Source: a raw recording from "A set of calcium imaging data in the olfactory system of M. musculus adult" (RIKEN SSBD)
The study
In vivo two-photon GCaMP imaging of the adult mouse olfactory system (sensory neuron cell bodies, their axon terminals in glomeruli, mitral/tufted cells), comparing activity during nasal airflow and during odors.

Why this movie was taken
It is one trial of a series on mechanosensory (airflow) responses, not selected for its content. It shows olfactory sensory neuron cell bodies in the epithelium; GCaMP (variant not recorded) brightens when calcium rises. Artificial sniffing, one cycle per 0.6 s (inferred), then probably an unnamed odor; site and odor are inferred from a folder name. Stimulus times are not recorded: onset near 49 s is inferred from other trials and unconfirmed here. Both panels show the same 509 x 24 µm strip, 0.66 µm per displayed pixel (enlarged 3x). Top: fluorescence, lightly smoothed. Bottom: dF/F against the mean of 42-47 s, 3 µm blur, offset not subtracted; black no change, red +18%, yellow +48%, white +90% or more, blue -15%, cyan -30%. 282 frames, 0.106 s apart, each the mean of 3 scans, from 30.0 to 59.8 s of a 60 s recording; the first 30 s are not shown. No motion or bleaching correction; airflow may move the tissue.

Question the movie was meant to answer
Does fluorescence in individual cell bodies change during artificial sniffing and any odor delivery, and if so when, where and for how long?

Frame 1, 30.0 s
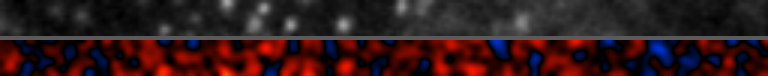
Olfactory sensory neurons fill this strip of epithelium, and roughly ten of their cell bodies stand out in GCaMP fluorescence against a dimmer background of other labelled tissue. From other work, each neuron sends a dendrite to the mucus, where its cilia carry usually one odorant receptor type. Receptor activation works through Golf and adenylyl cyclase III to raise cAMP, opening cyclic nucleotide-gated channels. Calcium enters, chloride efflux adds depolarization, and spiking opens voltage-gated calcium channels in the soma, so GCaMP there reports the neuron's overall excitation. Some of these neurons also respond to airflow pressure, apparently through the same cAMP cascade. The trial asks which cells respond to sniffing airflow and which, if any, to a later odor.

The neurons now look unstimulated by odor, and no cell clearly stands out as active. The brightest somata may have more GCaMP, higher resting calcium or a better focal position; a single frame cannot separate these. Main-group somata lie about 10-17% above the 42-47 s reference, and the tissue between them about 4%. Because nearly the whole group shares this excess, noise or a slightly different focal position explains it better than firing in particular cells. Whether sniffing already drives some calcium cannot be judged yet.

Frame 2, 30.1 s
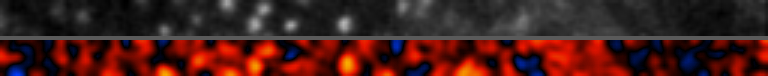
The sensory neurons brighten together rather than one by one, so the change is unlikely to be firing in particular cells. Most main-group somata rise to about 20-30% above reference, including the mid-strip neuron and both cells of the close pair, and the tissue between them rises about 7%.

Meanwhile, the soma farther along the strip, beyond the main group of bright cells, becomes dimmer and more diffuse and falls about 7% below reference, while a dim soma just before it does not change. GCaMP usually takes several hundred milliseconds to lose its signal after calcium falls, so a loss this abrupt in one cell, beside a gain in its neighbours, suggests that the tissue has moved relative to the focal plane. This interval covers only about a sixth of the inferred sniff cycle, so airflow could be the cause, though one step cannot show that. A real calcium rise should outlast this moment in some somata and decay gradually.

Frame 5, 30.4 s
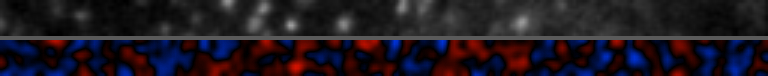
The sensory neurons show no convincing calcium transient; the tissue has briefly moved relative to the focal plane and come back. Most main-group somata stay about 10-35% above reference until 30.3 s, then return close to it by 30.4 s. GCaMP normally loses calcium too slowly to shed so much signal in about 0.1 s, and the tissue between somata drops in the same step, which one cell's activity cannot explain.

The soma farther along, diffuse while the others were bright, now sharpens and rises from about 5% below reference to 10% above. This opposite behaviour fits cells at different depths moving in and out of focus. A matching event, about 0.4 s long with the same somata up and the far soma down, occurs once in two sister trials of this field, at 36.6 and 41.0 s. Its timing is not fixed, so a spontaneous body movement is likelier than the sniff pump.

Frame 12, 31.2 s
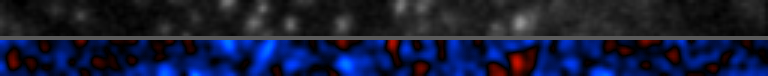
Many sensory neurons now look dimmer, but probably because the tissue has moved rather than because their calcium fell. The main group of bright somata stays near or slightly above reference to about 30.7 s, then fades until several lie roughly 15-20% below it at 31.2 s. Tissue between them dims too, by about 4%, which points to a shared cause. A common calcium decline, or loss of sniff-driven firing, is possible but would have to involve nearly everything labelled here.

The soma beyond that group does not join them. It is at reference at 30.5 s, then rises to about 10% above by 30.8 s and stays there to 31.2 s. This fits cells at different depths crossing the focal plane, although a small calcium rise in that neuron remains possible.

This is the first clear dip below reference, so it says nothing yet about a 0.6 s sniff rhythm.

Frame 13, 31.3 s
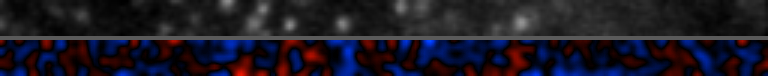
The sensory neurons return to roughly their reference fluorescence within about 0.1 s, so the dip at 31.2 s was brief and not a lasting fall in calcium. Several main-group somata recover from about 15-20% below reference to near it, and the tissue between them recovers in the same step, leaving a patchy mix of small rises and falls. GCaMP can brighten this quickly when calcium enters, so speed alone does not exclude firing. However, a rise shared by somata and the tissue between them, which only restores the baseline, fits tissue returning toward its earlier position better than many neurons firing together.

The soma beyond the group stays distinct and about 8% above reference, only slightly less than before. It therefore does not mirror the others this time, which weakens the simple opposite-focus account for this step. A small calcium elevation in that neuron remains possible, but its rise is within the range of its frame-to-frame fluctuations.

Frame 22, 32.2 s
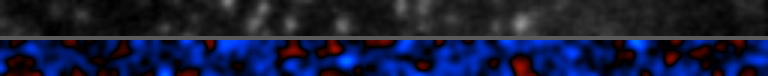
The sensory neurons still give no separable calcium response; their labelled tissue is moving again. Main-group somata dip about 10% near 31.6 s, look sharpest and slightly brighter at 31.9 s, then fall by 32.1 s and lie roughly 10-16% below reference at 32.2 s. Tissue between them dims by about 5%, so a shared cause is likelier than several neurons falling silent together.

The soma beyond the group tends the other way: it loses its excess at 31.9 s, when the others are brightest, and is back about 8% above reference as they fade. This supports the opposite-focus account, although brief firing there is not excluded.

Dips at 31.2, 31.6 and 32.2 s are about 0.5 s apart, close to the 0.6 s inferred sniff. Three uneven dips cannot prove that rhythm, but motion driven by each sniff is now a reasonable suspicion.

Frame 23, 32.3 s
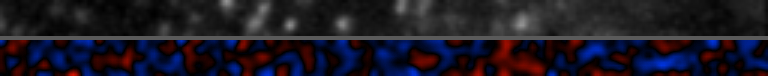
The sensory neurons return to about their reference fluorescence within roughly 0.1 s, so the dimming at 32.2 s was another brief shared dip rather than a lasting fall in calcium. Main-group somata look sharper again, and the tissue between them recovers in the same step, leaving small rises and falls that do not follow cell outlines. As in the recovery at 31.3 s, tissue moving back toward its earlier depth explains this better than many neurons firing together.

The soma beyond the group becomes slightly more diffuse, while a modest excess now spreads into the tissue beside it. Calcium entering that one neuron should brighten mainly its own cell body, so a small shift or flicker is likelier, although weak activity in neighbouring processes cannot be excluded. No neuron yet shows a separable response to sniffing, and one more recovery does not establish a 0.6 s rhythm.

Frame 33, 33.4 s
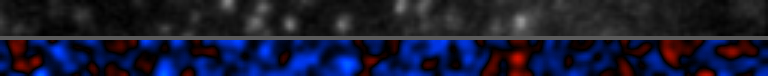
The sensory neurons stay near reference for most of this second, then go through another shared dimming that fits tissue movement better than falling calcium. One main-group soma rises roughly 12% at 32.5 s but is back by 32.6 s, too brief to separate from flicker. At 33.3-33.4 s several somata lie about 10-15% below reference and the tissue between them a few percent, a loss arising within about 0.2 s and not confined to cells.

The soma beyond the group again opposes them, at roughly 10-14% above reference. This supports the opposite-focus account, but its rise is already visible at 33.2 s, before the others dim, so a small calcium increase there is not excluded.

Counting the weak dip at 32.9 s, the dips at 31.2, 31.6, 32.2, 32.9 and 33.4 s are 0.4-0.7 s apart and average 0.55 s. That is close to one per inferred sniff. Their unequal depth suggests that a second, slower movement is added.

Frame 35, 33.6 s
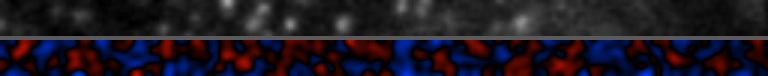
The sensory neurons regain roughly their reference fluorescence over about 0.2 s, so the dip at 33.4 s was another brief, shared dimming rather than a lasting fall in calcium. Recovery is more gradual than after the two earlier clear dips. By 33.5 s the tissue between somata has partly recovered, while two main-group somata are still about 17% below reference; by 33.6 s those cells are back near it and only a patchy mix of small rises and falls remains. The lag could mean that these cells lie at a slightly different depth, but a one-frame delay is also within flicker.

The soma beyond the group stays about 10% above reference at 33.5 s, then eases to about 6% as the others recover. This small reversal fits the opposite-focus account, but its change is too small to settle it. No neuron shows a separable response to sniffing.

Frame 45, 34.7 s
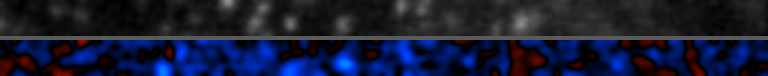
The sensory neurons dim together again at 34.7 s, after a weaker dip at 34.0 s, and this now looks like a movement repeated with every artificial sniff rather than a fall in calcium. At 34.5 s most main-group somata are close to reference; by 34.7 s several are blurrier and about 10-20% lower, and the tissue between them has dimmed too.

The soma beyond the group keeps a slight excess, about 3-5%, and does not become more compact. It escapes the dimming rather than clearly opposing it, so support for the opposite-focus account is weaker this time.

Dips now fall at 31.2, 31.6, 32.2, 32.9, 33.4, 34.0 and 34.7 s. Their mean spacing of just under 0.6 s matches the inferred sniff cycle, and the rhythm exceeds what shuffled frames give. The strong dips come roughly every second cycle, so a slower movement, possibly the animal's own breathing, may add to it. In comparable work breathing is rerouted through a tracheotomy while air is drawn through the nose separately (PMC6597857), but neither is recorded here.

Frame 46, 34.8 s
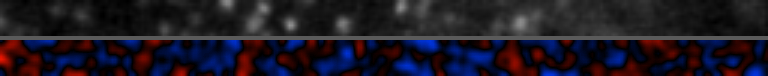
The sensory neurons regain roughly their reference fluorescence within about 0.1 s, so the dimming at 34.7 s was again brief and shared, not a lasting fall in calcium. Main-group somata look sharper. One of them swings from about 20% below reference to slightly above it, but the tissue between cells recovers in the same step, leaving patches about 10% either side of reference. Calcium entry could brighten one soma this fast, but a rise shared with its surroundings that mostly just restores baseline fits tissue returning toward its earlier depth better.

The soma beyond the group changes little: a slight excess remains mainly along one side of it, and it does not blur as the others sharpen. Opposite focus is therefore unsupported in both the fall and the recovery of this dip, perhaps because the movement was smaller or partly sideways. A stronger patch at one end of the strip has no distinct cell body beneath it, so it is not evidence of a sniff response.

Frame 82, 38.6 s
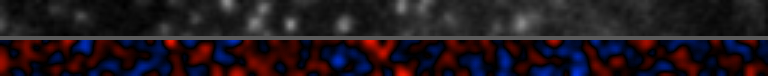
The sensory neurons show no lasting calcium response over these nearly four seconds, but they keep dimming and recovering together about once per inferred sniff. Main-group somata and the tissue between them dip at 35.9, 36.5, 37.1 and 38.2 s, about 0.6 s apart or twice that where a weak cycle is lost in flicker. The somata swing by about 4% either side of their mean, the tissue by about 1%, and the bright group also shifts sideways by a fraction of a micrometre in the same rhythm. Movement driven by the sniff is therefore the best explanation. Sniff-locked calcium riding on top cannot be excluded, since most sensory axon terminals do follow sniffing in the anesthetized bulb (PMC7378796).

One cell of the close pair rises about 13% at 36.7 s and has lost it by 36.8 s, which is within flicker. The soma beyond the group gradually loses its earlier excess, from about 7% to 1% above reference, probably a slow change in depth.

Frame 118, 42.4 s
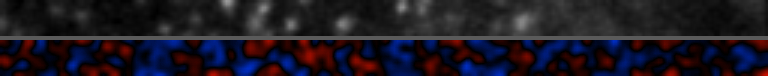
The sensory neurons show no lasting calcium response over these four seconds. The shared sniff-rate fluctuation continues more weakly, at about 3% in the somata, with dips at 39.2, 40.2 and 41.3 s among others. At 39.2 s one well-separated main-group soma falls about 14% below reference while others dim more weakly, and it is back by 39.3 s. A loss confined to about 0.1 s fits a small movement plus flicker better than one neuron falling silent.

Underneath, the main-group somata drift up by a few percent, most clearly the cell at the group's far end, from about 9% below reference to near it. The drift is upward, so bleaching does not dominate, and it is too slow and too general to be a response to single sniffs. A slow change in depth is the likeliest cause. Any steady calcium level maintained by ongoing sniffing would be hidden, because the reference is probably also taken during sniffing.

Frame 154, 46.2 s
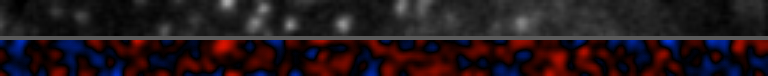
The sensory neurons go through further shared dips and recoveries, with no lasting calcium response in any cell. At 43.6-43.7 s several main-group somata blur and fall roughly 10-15% below reference, tissue between them dims by about 2%, and all are close to reference again by 43.8 s. Smaller dips follow at 44.7 and 45.7 s. These times are multiples of about 0.6 s from the earlier ones, so sniff-driven movement still explains them better than many neurons losing calcium together. The soma beyond the group does not brighten or sharpen at 43.7 s, so opposite focus is unsupported here.

At 46.2 s the strip averages only 1-2% above reference. A nonresponding soma at the strip's edge beside the close pair reaches about 15%, where a small sideways shift could bring more of it into view; a brief calcium rise would need to persist to be believed. Because these moments mostly lie inside the reference window, their average is near zero by construction and cannot reveal a steady sniff-driven calcium level.

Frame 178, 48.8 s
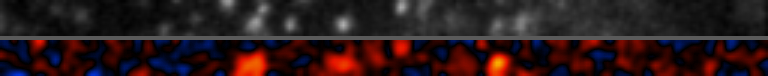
Selected olfactory sensory neurons now brighten in the first pattern that looks like a calcium response. The dim soma just before the one beyond the group leads. It rises about 13% at 48.3 s, well outside its earlier flicker of about 3%, and reaches 27% by 48.5 s and 35-40% by 48.8 s. The lower cell of the close pair and a nearby main-group soma follow at about 48.7 s, and a soma at the strip's edge between that group and the dim soma at about 48.8 s. These three reach about 15-30%.

Unlike the shared dips, including one of ordinary depth at 47.9 s, these rises follow cell outlines: the pair's upper cell, the next main-group soma and the soma beyond the group stay near reference. The dim soma had shown no sniff-rate movement at all. Movement would rarely spare such close neighbours, so calcium entry in selected neurons is likelier.

The dim soma starts at 48.3-48.4 s in three sister trials too, so a scheduled stimulus drives it. An odor fits this timing and selectivity, but a change in airflow remains possible.

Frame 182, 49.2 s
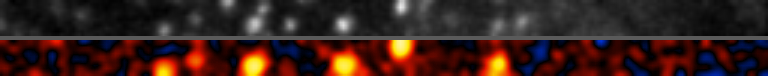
Calcium is now clearly accumulating in a selected set of sensory neurons. The rises at 48.8 s persist, even while surrounding tissue dims slightly at 48.9 s, and then grow: the lower cell of the close pair and its main-group partner reach roughly 60% above reference by 49.2 s, and the strip-edge soma somewhat more. This answers the persistence question and makes movement an unlikely main cause, as the pair's upper cell, the soma between the two responders and the one beyond the group stay near reference.

Recruitment is staggered. The dim soma leads, reaching about 60% at 48.9 s and then levelling off, while a previously quiet soma at the group's far end rises from 49.0 s to about 50%, and its faint neighbour to 25-30%. Differences in receptor sensitivity or stimulus arrival at the cilia could produce this order.

An odor acting through cAMP is likely, but since the first rises precede 49.0 s, that inferred onset is probably slightly late. An airflow change is not excluded.

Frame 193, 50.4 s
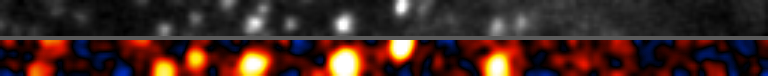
The selected sensory neurons keep their calcium high for more than a second, and more cells join as the rapid recruitment gives way to slower growth. The main-group partner and the strip-edge soma climb to about 90% above reference or more by 50.1 s. The dim soma resumes its rise after its pause and reaches a similar level. The pair's lower cell reaches about 80% by 49.8 s and 90% by 50.4 s. The soma at the group's far end grows to about 50-60%, and its faint neighbour peaks near 50% at 49.7-49.8 s, then settles around 40%.

Two weaker cells beyond them respond too: a dim soma at the strip's edge reaches 20-25% from 49.8 s, and a faint one at the opposite edge about 20%. The same places brighten in sister trials, so these are real responders.

The pair's upper cell, the soma between the main responders and the one beyond the group remain near reference, so the selectivity holds. Continuing transduction and spiking probably keep calcium entry above its removal. No clear 0.6 s steps are seen, though slow GCaMP decay could smooth them. Unequal levels may reflect receptor sensitivity, adaptation or background light. Odor remains likelier than an airflow change, but unproven.

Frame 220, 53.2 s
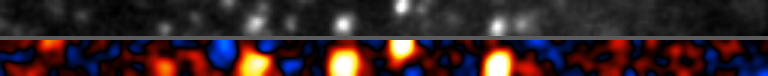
Calcium now follows different courses in different sensory neurons. The dim soma keeps gaining, from about 110% to nearly 170% above reference judging by its fluorescence, since its dF/F display is saturated. The main-group partner and the strip-edge soma hold a plateau at or above about 105%, where their fluorescence is also partly clipped. The pair's lower cell reaches a peak averaging about 105-115% between 51 and 52.5 s, with sniff-rate ripples of roughly the same proportion of its brightness as before.

The weaker pair of cells is already losing calcium. The far-end soma peaks near 65-70% at 50.5-51.2 s and is down to about 40-45% by 53 s. Its faint neighbour falls from about 40% to 25-30%. The dim edge soma beyond them does not decline: it creeps from about 22% to 30%. Calcium-dependent adaptation of transduction, or a weakening stimulus falling below some cells' sensitivity first, could explain the difference.

A dip at 53.2 s is partly movement, as nonresponding somata blur and dim by 10-18% too. The pair's upper cell and other nonresponders never join in, so selectivity holds.

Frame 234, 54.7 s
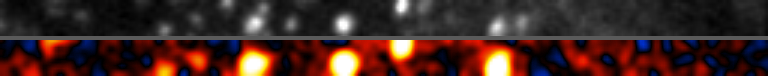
The strongly responding sensory neurons keep their calcium high nearly six seconds after the first rises, but their courses continue to part. The dim soma has stopped climbing and holds around 170% above reference in fluorescence. The main-group partner and strip-edge soma remain at about 100-105% or more, partly clipped. The pair's lower cell recovers from the dip at 53.2 s as unresponsive somata sharpen, confirming that step as mostly movement, yet its average has slipped from its peak of about 110% to roughly 95-105%, so a slow decline has probably begun.

The weaker responders keep fading beneath the sniff-rate fluctuation: the far-end soma averages about 35-40%, down from 65-70% at its peak, and its faint neighbour about 20-25%. The dim edge soma beyond them stays near 28%.

The pair's upper cell, the soma between the main responders and the one beyond the group still do not respond. Partial adaptation or a weakening stimulus could produce this unequal loss. Continued calcium entry is likely in the strong cells, since slow GCaMP decay alone should show more decline. Whether odor is still present is unknown.

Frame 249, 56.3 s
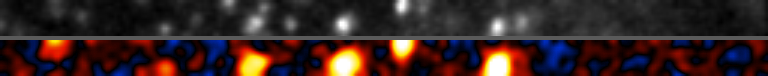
Calcium is falling in the pair's lower cell, while the other strongly driven sensory neurons stay high about eight seconds after the first rises. This cell dips at 55.4 s together with surrounding tissue, partly from movement, and rebounds by 55.8 s, but each rebound is lower: its average goes from about 98% above reference at 54.7 s to 78% near 56 s, while nearby tissue is close to reference. The main-group partner and strip-edge soma slip only slightly, to about 95-100%, and the dim soma still holds near 165-170% in fluorescence beyond the display limit.

Adaptation, or a falling stimulus crossing cells' thresholds at different times, could explain this unequal decline. The far-end soma is down to about 30% and its faint neighbour to about 15-20%. The dim edge soma beyond them has not declined and averages about 30%, so it loses calcium more slowly than these two although it responds no more strongly. The nonresponders still stay out.

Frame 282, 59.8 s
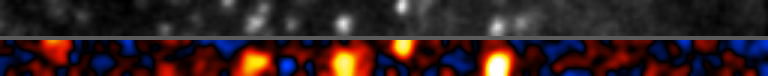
Calcium is now falling in all four strongly responding sensory neurons, although none of them is back at baseline 11 s after the first rises. The pair's lower cell continues its decline, from about 80% above reference to 50-60%. The strip-edge soma falls from about 90% to 68% and the main-group partner from about 97% to 70%. At 57.5 s responders dip along with nonresponders and surrounding tissue, so that step is mostly movement, and the last frame may exaggerate the loss because the soma between the responders is also dim.

The dim soma stays at the dF/F display limit, but its fluorescence shows that it too is falling, from about 165% to 140%. The two weaker responders average about 10-20%, and the dim edge soma about 20-25%.

The losses spread over several seconds, slower than GCaMP usually decays, so drive is probably tapering through adaptation or a fading stimulus rather than stopping at once. This trial therefore shows a selective, sustained response from 48.3 s. Sniffing shows up as a shared 0.6 s fluctuation, best explained by movement, and no calcium signal locked to it can be separated; odor is likely but unconfirmed.

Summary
Olfactory sensory neurons turn receptor activation at their cilia into depolarization, probably through cAMP; calcium entry during spiking then brightens GCaMP in the soma. From 30.4 to 48.3 s no cell body showed a separable calcium response. Somata, and more weakly the tissue between them, dimmed and recovered together every 0.60 s, the inferred sniff cycle, by about 4% either side of their mean. Nonresponders fluctuated as much as responders, and the tissue also shifted slightly sideways, so sniff-driven movement is the best explanation. A brief strip-wide excess at 30.0-30.3 s was probably another movement.

Calcium rose first in the dim soma, at 48.3 s, then in the close pair's lower cell, its main-group partner and the strip-edge soma by 48.8 s. The far-end soma and its faint neighbour joined at 49.0 s, and two weak edge cells soon after. The pair's upper cell and other neighbours stayed near reference, as expected if cells carry different receptors. The far-end soma and its neighbour declined steadily from about 51 s, the pair's lower cell from about 53 s, and by 58-59.8 s all four strong responders were falling, probably as adaptation or a fading stimulus let removal exceed entry. None of the four had returned to baseline.

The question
The movie answers this partly. It clearly shows a late, selective response in individual cell bodies, beginning at 48.3 s and lasting at least 11 s in the four strong cells. Its end was not recorded. The same cells responded at the same time in three sister trials, so a scheduled stimulus drives them.

The cause is less certain. Timing and selectivity favour odor, but a change in airflow could also recruit particular cells, and stimulus times are missing.

For sniffing, fluorescence does change at 0.60 s in most somata, but the change is shared with nonresponders and with the tissue between cells. It therefore cannot be read as calcium, and a small sniff-locked calcium signal beneath it is not excluded. Steady sniff-driven calcium would also be hidden, because the reference probably includes sniffing.

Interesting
1. The dim soma started about 0.4 s before the other strong cells, yet kept rising longest, to about 170% near 54 s, before falling to 140%. It may carry a more sensitive receptor, giving earlier recruitment and later decline. Confidence is high for the order, which recurs in sister trials, and low for the cause; its low baseline may inflate the size but not the timing. Test: odor concentration series with timed delivery.

2. A dim edge soma rose from about 49.1 s to only 20-30%, but held that level to about 57 s while the stronger far-end soma lost more than half of its response. Response size and duration are therefore not simply linked; cells may differ in adaptation. Confidence is moderate, as it repeats in sister trials. Test: long odor steps of fixed concentration, comparing decay among cells.

3. The 0.60 s fluctuation has nearly the same phase, relative to the start of recording, in all four trials, as expected from a sniff pump timed with the recording and not from the animal's own breathing. A weaker movement at about 0.9-1.2 s varies between trials and may be breathing. Confidence is high for the rhythm, moderate for movement as its cause, low for breathing. Test: record sniff pressure and respiration, with a calcium-insensitive second label to separate movement from calcium.

